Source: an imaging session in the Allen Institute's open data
# Inhibitory neurons in visual cortex keep signalling changes after the mouse stops reporting them

Forty-four minutes into a training session, a mouse that had caught three out of four changes in a flashing grating stopped answering them. For twelve and a half minutes it performed at chance, and then it resumed. The inhibitory neurons of its primary visual cortex showed almost no sign of the interruption. They marked the ignored changes about as strongly as the rewarded ones.

What did distinguish these cells was their depth. Cells near the surface favoured vertical stripes, and many grew active in the pauses between flashes. Deeper cells more often favoured horizontal. Running raised the activity of nearly all of them, and so did the brief push the mouse gave whenever it went to lick.

## The circuit and the task

Cortical inhibition comes from several families of cells. Parvalbumin (PV) cells inhibit the cell bodies of excitatory neurons, and somatostatin (SST) cells inhibit their dendrites. VIP cells mainly inhibit other inhibitory cells, and neurogliaform cells spread slow inhibition through the top layer. The mixture shifts with depth, with neurogliaform and VIP cells common near the surface and PV and SST cells further down.

In this six-month-old female, inhibitory neurons of all families carried the calcium indicator jGCaMP8s. Two-photon imaging followed 740 cell bodies for an hour in eight planes, each 400 µm wide, from 50 to 340 µm deep. That spans roughly layer 1 to the top of layer 4. No cell appeared to be counted in two planes. The families cannot be told apart here, so any family name attached to these cells is a guess. Activity is given as percent change from baseline fluorescence (ΔF/F).

The mouse, head-fixed on a wheel, was at an early stage of a change-detection task. A grating flashed for a quarter of a second, followed by half a second of grey. After 10 to 126 identical flashes, and a few seconds' pause in licking, it switched between vertical and horizontal, and a prompt lick earned water. Each orientation came in two versions, rotated by half a turn. There were 4,799 flashes and 173 changes, nine of which brought free water.

The mouse had partly learned the rule. In the first 44 minutes it caught 77% of changes, slipping from 91% to 56% in the last 11 of those minutes. But it also started a bout of licking about every four seconds, and it answered 35% of comparably timed repeats.

## The change signal outlasts the behaviour

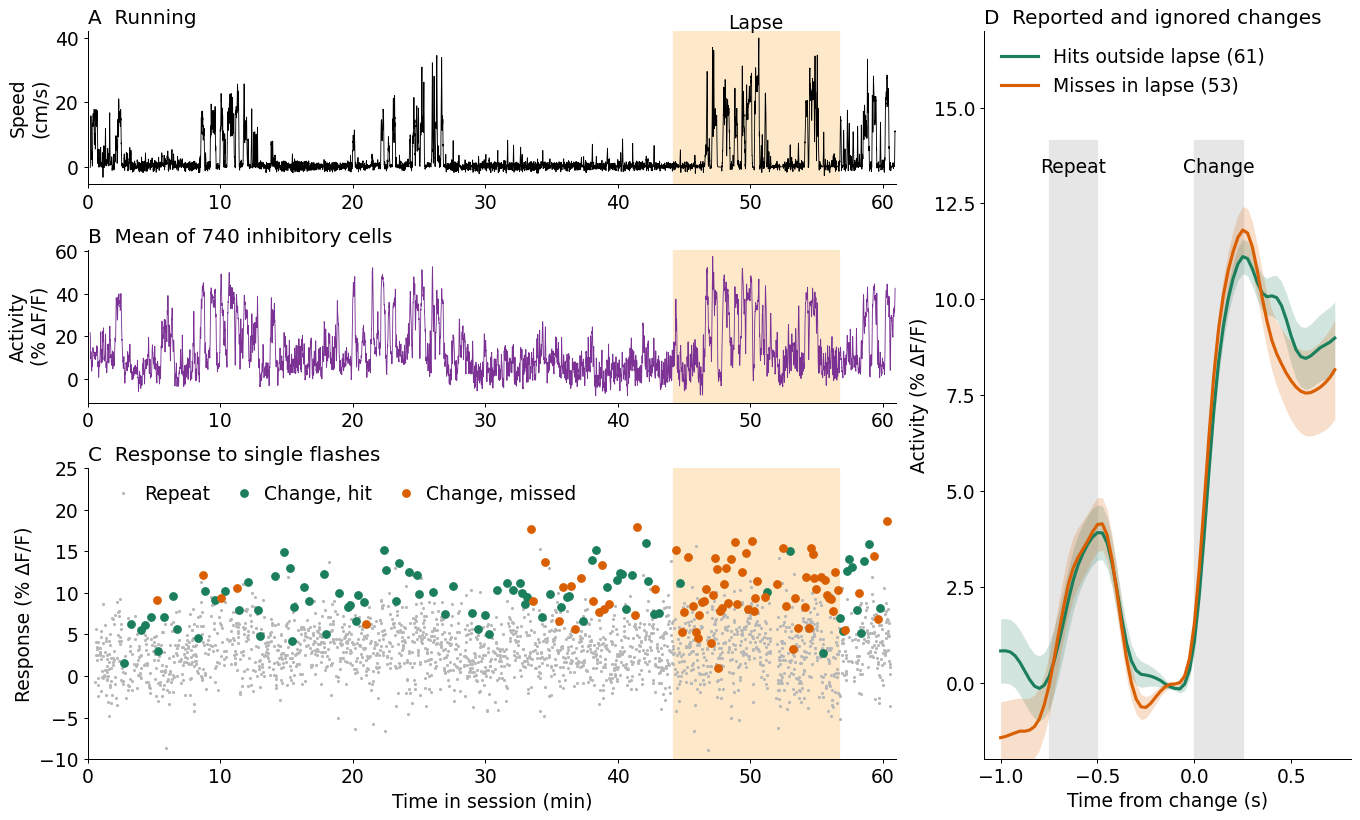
During the lapse, shaded in the figure, the mouse caught 4 of 57 changes, no better than its 9% chance rate. It was awake. It still licked, at about half its earlier rate, and it ran during 28% of flashes, up from 11%. Afterwards it caught 10 of 15 changes.

In the first quarter second of a change, on trials where licking had not yet begun, the average cell rose by 9.1% on hits outside the lapse and by 10.0% on misses within it (panel D). Running enlarges this response, but the match held when the mouse sat still, at 8.4% and 8.5%. The response also grew over the hour. Allowing for that and other differences between trials leaves a shortfall during the lapse of about one percentage point. This is at the edge of what these trials can resolve, and the true loss could be anything from nothing to a quarter of the response.

Single flashes were informative too. The pattern of activity that marked changes during the rest of the session identified 50 of 60 changes in the lapse, free-water trials included, and mistook only 4% of repeats for changes.

The mouse's opposite errors were just as poorly explained by these cells. Repeats that provoked a lick evoked 3.8%, slightly more than the 3.0% of repeats it let pass, but only 1 to 2% of them resembled a change. The local circuit therefore distinguished changes from repeats far better than the animal did. Both the lapse and the false alarms probably arose in circuits that decide whether to act, though excitatory cells, which were not recorded, could have behaved differently.

## A change boosts the response for one flash

Across the session a change evoked 9.7%, against 3.6% for the repeat just before it. Of the 740 cells, 469 (63%) responded significantly more to the change, and only one responded less. The share was highest at 217 µm, where it reached 86%, and lowest in the dim top plane, at 39%.

In proportion, the boost did not depend on whether a cell preferred the new grating. Among orientation-selective cells, the response to the preferred orientation rose from 4.8% as a repeat to 13.1% as a change. The response to the other orientation rose from 3.1% to 8.2%. Both grew by a factor of about 2.7. Changes also recruited cells that repeats barely moved: the least responsive fifth went from 0.4% to 4.2%.

The boost was brief. Spiking estimated from the calcium signal, on changes without licking, rose to 1.8 times the repeat level and was back to 0.8 times by the next flash. Longer runs of repeats may have added a little, about one percentage point per doubling of their length, but this appeared only after allowing for running and time in the session.

The probable mechanism is adaptation of the inputs. Repetition weakens the pathways carrying one orientation, and a change arrives through rested ones. An inhibitory cell that pools inputs of both orientations would then be boosted in both directions, as these were. A model built on depressing synapses reproduces neural responses and errors in the natural-image version of this task (Hu et al., 2021, PLoS Computational Biology). Such a mechanism needs no attention, which fits its survival through the lapse. Because every change here was also a rare event, a separate surprise signal cannot be excluded.

## Running moves nearly all the cells together

The largest swings in activity followed the wheel (panels A and B above). Running raised the activity of 94% of cells and lowered it in 2%. The population mean went from 5% at rest to 34%, a step three times the size of the change response. One shared fluctuation accounted for 41% of the cells' flash-to-flash variance and tracked running speed with a correlation of 0.74.

This fluctuation continued when the wheel stopped. In the stillest periods it made up 21% of the variance left unexplained by the gratings, and the cells most involved were those most excited by running (correlation 0.82). Running thus seems to push the circuit along an axis on which it also wanders at rest, probably with arousal. Resting activity drifted from about 8% in the first half hour to 2.5% in the next quarter hour, as performance began to slip. The lapse itself did not stand out, averaging 5.5% against 5.1% outside it.

Cells were coupled more by depth than by sideways distance. At rest, pairs in neighbouring planes correlated at 0.21 when nearly on top of each other and still at 0.18 when over 300 µm apart sideways. Pairs separated by more than 150 µm in depth correlated at only 0.12, even when directly aligned. Noisier signals in the top and bottom planes may exaggerate this contrast.

Other work shows that running excites VIP, SST and PV cells alike during visual stimulation (Pakan et al., 2016, eLife). Sensitivity to brain state varies among subtypes along with their receptors for acetylcholine (Bugeon et al., 2022, Nature). Widespread neuromodulation acting on a layered mixture of cell types could produce the pattern seen here.

## Most cells rise when the mouse lunges to lick

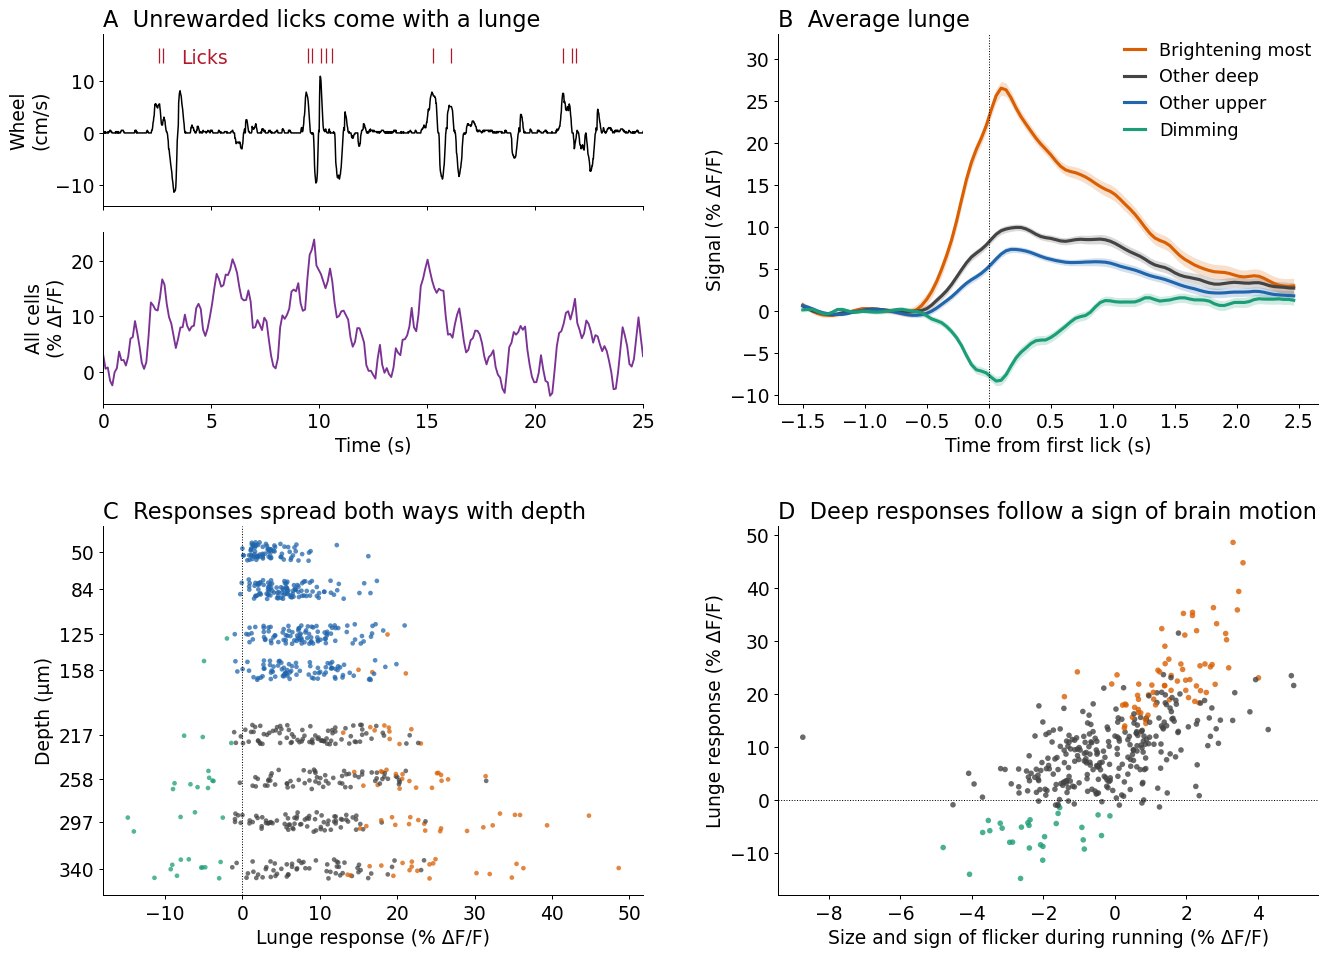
This mouse licked with its body. Of 425 isolated, unrewarded bouts begun from rest, 98% came with a forward push on the wheel, typically about 2 cm, and 85% with a backward one as well. These lunges show what the circuit does when the mouse acts with no change and no reward.

Ninety percent of cells rose during a lunge. The average gain was 11% below 200 µm and 7% above, so a lunge moved the population about as much as a change did. Activity reached half its peak about 0.2 s before the first lick, together with the wheel. It rose as much, by 9%, on 40 small wheel movements with no detected lick, so it seems to follow body movement more than the tongue. A plausible guess is that a lunge briefly engages the same inputs that running holds on. Much of the activity around a successful lick would thus occur without any change on the screen.

Deep cells also differed far more among themselves (panel C). Some 19% of cells below 200 µm, against 1% above, brightened strongly, by about 25% on lunges not used to pick them. They formed one tail of a continuous spread. At the other, about 30 cells, also nearly all deep, dimmed by 6%.

Much of this spread probably comes from the brain shifting under the microscope, which carries some cells into focus and others out of it. Relative to their neighbours, the brightening and dimming cells traced mirror images, equal in size and peaking at the same instant (panel B). They also flickered in opposite directions from one image to the next while the mouse ran without licking, as shaking tissue would make them do. This flicker was strongest in the deep planes, where it predicted a cell's lunge response with a correlation of 0.67 (panel D).

Allowing for the flicker removed the dimming and halved the bright cells' lead over other deep cells, from 16 to 8 percentage points. It left the general rise untouched. The remaining lead may be neural, since the bright cells also fluctuated weakly together during stillness. But movement in depth was not measured directly, and the session does not establish a separate class of movement cells.

## Ramping cells fill the grey gaps

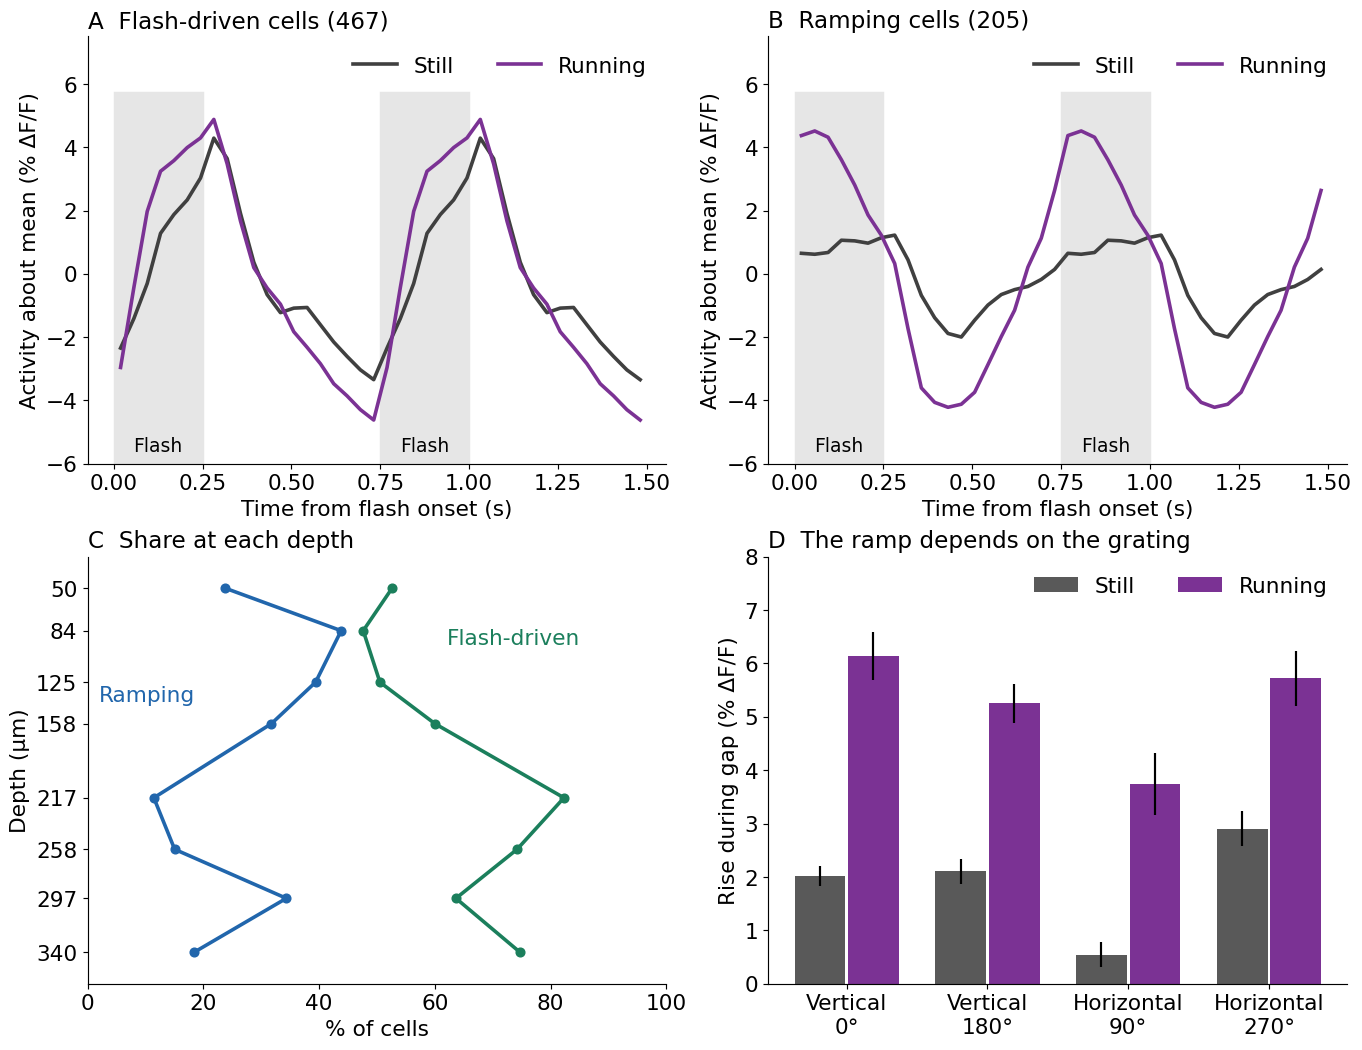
Most cells, 467 of them, simply rose with each repeated flash and fell afterwards (panels A and B show the average cycle twice). Another 205 (28%) began to climb about 0.2 s after the grating vanished and kept climbing until the next one arrived. Lingering indicator cannot produce a rise, and the surrounding tissue showed almost none. Ninety of these cells also gained a little more during the flash, so the two kinds overlap.

Ramping cells made up 39% of the population at 84 to 158 µm and 13% at 217 to 258 µm, with a second concentration of 34% at 297 µm. Running changed their rhythm markedly, and only about half as many cells ramped detectably at rest. Their rise late in the gap grew from 1.9% at rest to 5.2% in running, and their activity then peaked at flash onset and fell throughout the flash. In a running mouse, the balance of inhibition thus swings between two sets of cells, one rising with the stimulus and one between stimuli.

VIP cells ramp in this way between familiar natural images in well-trained mice (Garrett et al., 2020, eLife). The upper ramping cells are plausibly VIP cells, and this session shows that a similar pattern is already present at the grating stage of training.

A ramp looks like anticipation, but it may be an after-effect of the previous flash. It did not need the mouse to be working for reward, since at rest it was 2.6% in the lapse against 1.4% at other times. It also depended on the particular grating. At rest it was 2.9% after one horizontal version and 0.5% after the other, although timing and reward rules were identical (panel D).

One candidate is recovery from suppression. On the plain grey screen before the task began, ramping cells were 13 percentage points more active than just after flashing started, at similar running speed, though this rests on one transition. Yet the grating with the largest resting ramp left the cells most active throughout, which fits a delayed excitation better. No flashes were omitted, so an expectation of timing is not ruled out.

One result sits badly with the VIP guess. Reward activates most VIP cells across the cortex during early auditory learning, although more slowly in visual cortex than elsewhere (Szadai et al., 2022, eLife). Here the upper ramping cells rose equally at the start of rewarded and unrewarded bouts, by 8.3% and 8.9%. Half a second later they were less active after reward, at 4.2% against 7.8%, and no clear excess followed in the next two seconds. The two kinds of bout differ in movement and in the preceding stimulus, but these cells showed no added reward burst.

## Orientation preference turns over with depth

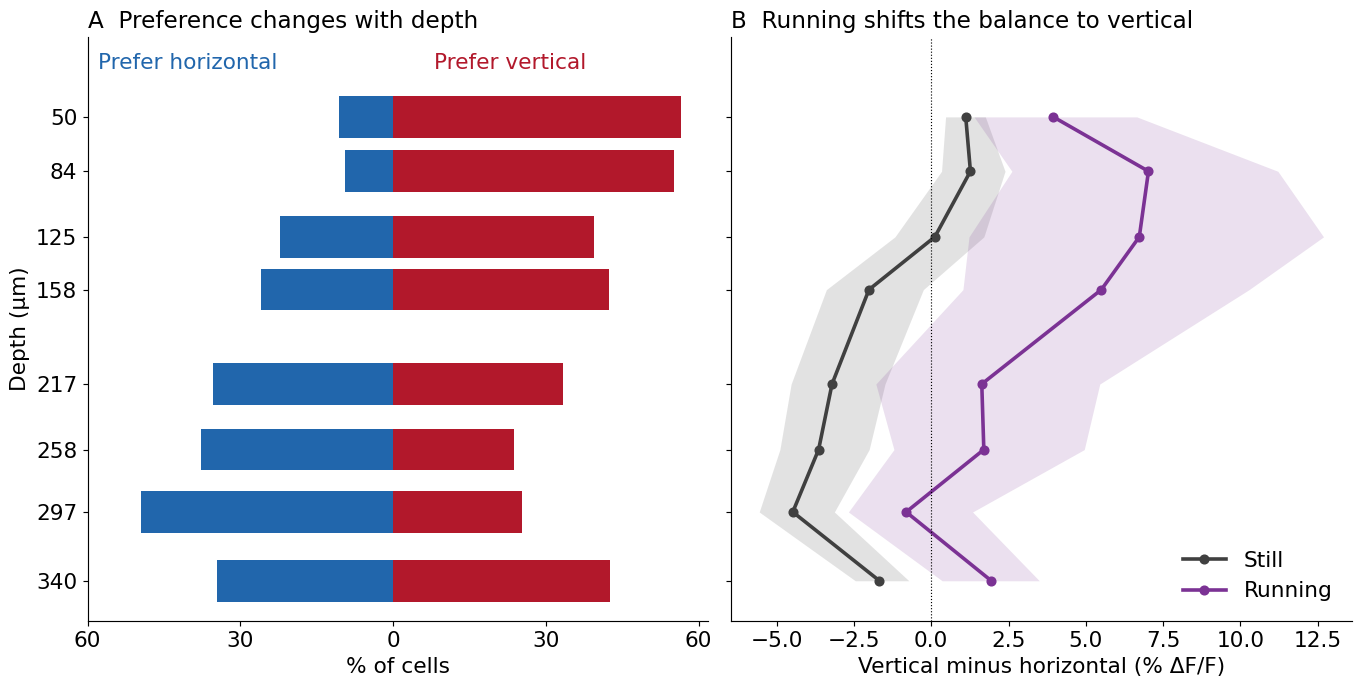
Inhibitory cells are generally broadly tuned, yet 68% of these cells were reliably more active during runs of one orientation, once movement and slow drift were allowed for. Their preferences held from the first half of the session to the second (correlation 0.89).

The preferences were sorted by depth. At 50 and 84 µm, 101 cells favoured vertical and 18 favoured horizontal. At 258 and 297 µm the balance was reversed, with 47 for vertical and 84 for horizontal. At 340 µm it was roughly even. A change of orientation therefore tended to shift inhibitory activity up or down the cortical column.

Running tilted the whole column toward vertical, by about 5 percentage points of ΔF/F (95% interval 2 to 8). The tilt lay in the cells' sustained activity rather than in their rise to each flash. It largely erased the horizontal bias of the deep cells, but the difference between depths stayed intact. Upper cells leaned further toward vertical than deep cells by 4.6 points at rest and 5.3 during running.

VIP cells are known to favour faint gratings moving front to back, the motion a running mouse sees (Millman et al., 2020, eLife). Such gratings have vertical stripes, so the same inputs might underlie the superficial bias. This is a guess, since the gratings here were stationary. The bias could also be peculiar to this patch of cortex.

## The cells tell apart gratings of the same orientation

The two horizontal gratings had the same orientation and the same meaning in the task, yet 41% of cells distinguished them. The two vertical gratings were distinguished by 21%. Most of the deep preference for horizontal came from just one version, the 270° grating.

These differences lasted through the gaps. In the final 0.2 s of grey after a repeat, the population identified the orientation without error. It told the horizontal versions apart on 99.9% of flashes and the vertical versions on 79%, where chance is 50%. Much of this persistence may be the slow decay of calcium, so it is weak evidence for a memory held in firing. The ramps are better evidence that a grating affects the circuit after it has gone, because they rise at different rates after different gratings.

Turning a grating by half a turn probably moves its light and dark stripes. The cells in this small patch view nearly the same part of the screen, so one version may place a dark stripe where the other places a light one. The inhibitory population would then report the local layout of light and dark as well as orientation, and some of its apparent orientation preference may have the same origin.

## What this session suggests

In this one mouse, inhibition in primary visual cortex was shaped by the stimulus, its recent repetition and the movement of the body, in proportions that changed with depth. Whether the animal was using the stimulus made little measurable difference. At this early stage of learning, the signal needed for the task was already strong and steady, and performance seems to have been limited by how it was used. Whether further training ties these cells more closely to choice, and which families the ramping cells belong to, remain open.

